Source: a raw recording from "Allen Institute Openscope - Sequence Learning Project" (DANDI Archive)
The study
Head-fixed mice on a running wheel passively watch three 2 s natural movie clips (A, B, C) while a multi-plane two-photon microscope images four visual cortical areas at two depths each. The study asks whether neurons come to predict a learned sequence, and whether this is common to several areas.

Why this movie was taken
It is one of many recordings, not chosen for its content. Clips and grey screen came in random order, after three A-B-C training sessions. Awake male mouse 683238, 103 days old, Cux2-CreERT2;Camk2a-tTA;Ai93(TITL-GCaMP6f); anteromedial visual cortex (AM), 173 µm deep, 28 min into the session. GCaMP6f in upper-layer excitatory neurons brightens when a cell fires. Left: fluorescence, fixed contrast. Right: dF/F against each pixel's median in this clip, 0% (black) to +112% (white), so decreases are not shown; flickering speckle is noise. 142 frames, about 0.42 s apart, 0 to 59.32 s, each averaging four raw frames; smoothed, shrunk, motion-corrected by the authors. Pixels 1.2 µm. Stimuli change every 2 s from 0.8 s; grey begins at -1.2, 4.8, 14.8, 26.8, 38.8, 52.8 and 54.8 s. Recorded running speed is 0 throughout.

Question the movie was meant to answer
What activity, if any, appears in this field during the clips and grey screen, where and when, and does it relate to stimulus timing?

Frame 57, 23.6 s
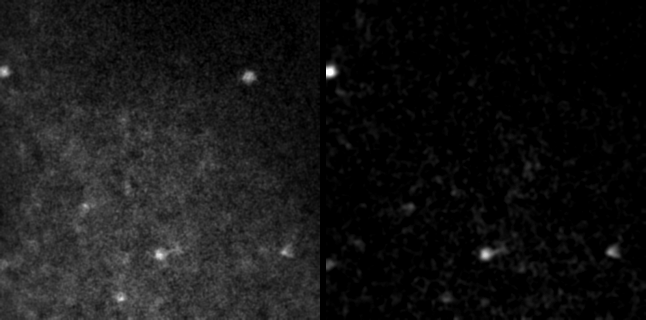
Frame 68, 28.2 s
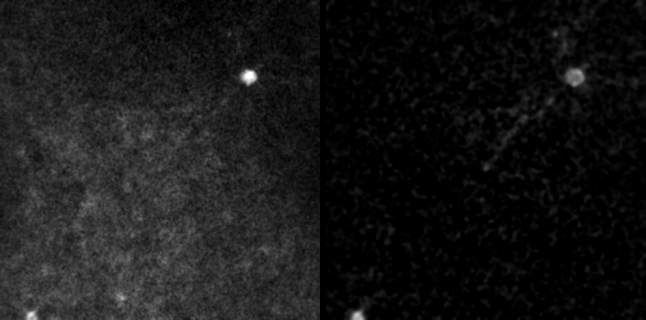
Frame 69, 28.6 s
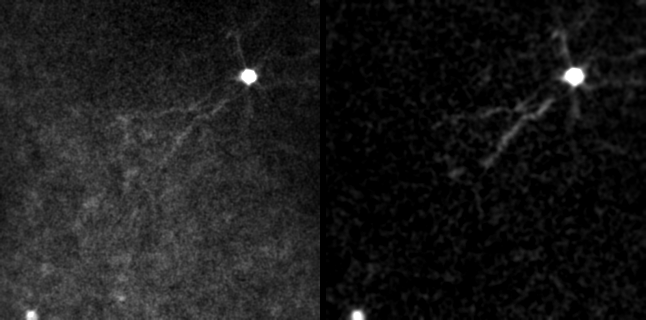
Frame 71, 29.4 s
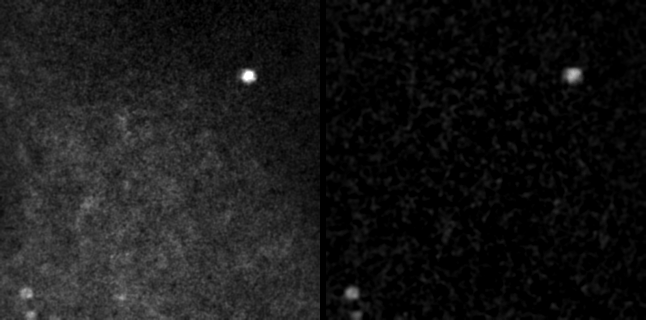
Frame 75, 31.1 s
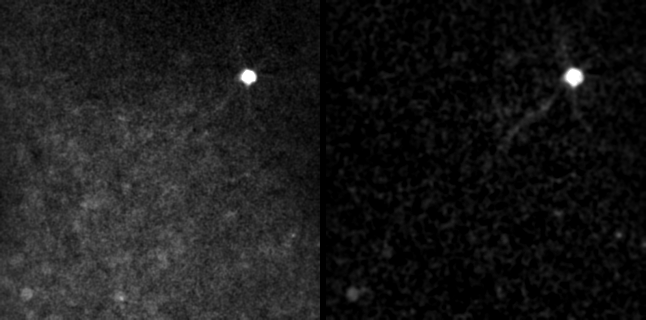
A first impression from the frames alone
Small late-clip-B signal at the base of the dominant neuron's long dendrites, separate from its bursts. Seen: a weak compact dF/F patch appears at the same place beside the dominant soma at 18.5, 38.7 and 50.5 s. These times are 1.7, 1.9 and 1.7 s into three different B clips. I do not see it in the other contact-sheet frames, and the dendrites beyond it are dark. At 18.5 s the soma is also slightly raised; at 38.7 and 50.5 s it is not. The notes do not describe it. Inference: it is either a small or out-of-plane neighbour tuned to the end of B, or local calcium in the proximal dendrite from clip-driven input that does not trigger a burst. The second would mean the 'unlocked' neuron receives stimulus-locked drive. It is weak, and late B is shown in only three contact-sheet frames, so confidence is low to moderate.

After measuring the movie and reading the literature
Faint spot brightens late in clip B
A faint spot beside a bright neuron brightened near the end of movie clip B, clearly in four of five showings and weakly in one, and is most likely a separate dim neuron and not part of the bright one.

Two tests that would settle the source, a z-stack and the paired plane, cannot be run here, and one check came out against my first version. I had written that the spot stays silent when the bright neuron bursts. That was produced by my own background ring, which contained the neuron's dendrites. With raw values the spot rises in bursts, by 80 or more units in seven of eight burst frames, about as much as other places at that distance from the soma (rank 21 of 36). Light from the bright cell therefore reaches the spot.

Seen: the spot brightens late in clip B. With ring subtraction, five of five B presentations exceed all 24 others. With three other backgrounds the count falls to 1, 2 or 4 of five, because two grey presentations contain bursts of the bright neuron. Without those two, 4, 5 and 5 of five B presentations exceed the other 22. The difference between B and the rest holds for every background (p <= 6e-4). Four presentations are clear and the one at 12.8 s is weak. Of the two the first reader did not use, one is clear and one weak. It is the best late-B site in the field (field-wide p = 0.013). Motion and repeated frames do not explain it, and it is visible in the plain fluorescence as well as dF/F.

Inferred: the source is most likely another cell. The spot is compact, about 11 µm across, 29 µm from the soma's centre, and lies between two dendrites without overlapping the thresholded mask. In its four listed bright frames the dendrites are flat, yet it is brighter (127 to 280 units) than in most burst frames (2 to 169). A visible stretch of the bright neuron should do the reverse. An out-of-focus dendrite with local input is harder to exclude, and I give it 8%. Leakage from the paired plane, 14%, would still mean another cell. What in clip B drives the spot is untested, and all of this concerns one spot in one minute.

Such responses are ordinary. Late-B cells appear in three of four other movies opened, clearly in two. Published recordings report movie-segment tuning in 97% of visual units, AM-PM included, and sparse, precisely timed episodes in V1. The record describes no single cells and searches found no source paper. Nothing is left as new beyond one more example.

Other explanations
1) Crosstalk from a cell in the paired plane: about 14%. For: peak excess about 11-20% of that of four other active somata (335 against 1712-3016). Against: dim cells are ordinary. Not testable here.
2) Local calcium in an out-of-focus proximal dendrite of the bright neuron: about 8% (raised after). For: the patch rises somewhat in bursts. Against: that rise is typical for its distance; no dendrite is resolved there; compact soma-sized shape; larger in late B than in bursts.
3) Soma glow or motion: about 1% for the late-B signal. Soma below its median at frames 93 and 121, shift unremarkable; discs round the soma show no like late-B peaks. At 45-46 the soma was decaying from a transient at frame 44, when the patch was dark. Glow does explain the burst rise.
4) Noise, selection or chance alignment: about 2%. The weakest trial (12.8 s) is near noise alone; field-wide p = 0.013 covers one clip and one window only.

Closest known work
Nearest opened: PMC10619982 (passages): 97% of LGN, V1 and AM-PM units are tuned to sub-segments of a movie, also in immobile mice. Same: AM, brief movie-locked response. Differs: units recorded over a different movie, no imaging of one dim cell. PMC8397750 (passages): V1 neurons answer repeated clips with sparse, precisely timed, stochastic episodes; same timing and variable size, differs in area. Left as new: nothing beyond one more example. Abstracts only: PMC7018721 (sparse reliable natural-image responses), PMC10849505 (sequence learning in V1), PMC6974354 (somato-dendritic coupling).

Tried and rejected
Withdrawn: 'silent in bursts', caused by dendrites in the subtraction ring. The low patch-dendrite correlation (-0.02) used the same ring-subtracted trace and is no longer used; the patch-soma correlation is also limited by display saturation. Same-distance discs rise in bursts but show no late-B peaks. Motion and soma centroid: no explanation. Automated ROI detection missed the patch because it is too dim. The dendrites show no late-B response. The B-onset bump in the averaged trace includes spill-over from B at 16.8 s into B at 18.8 s. Crosstalk search: nothing relevant.
Processing: each frame averages four raw frames and is smoothed, which blurs timing to about 0.4 s and could round a small structure, but cannot create a clip-locked signal. The patch is also seen in the left fluorescence panel, so the dF/F display did not create it. A single plane can mix light from above and below, and the paired plane. The one-minute excerpt limits B to five trials.

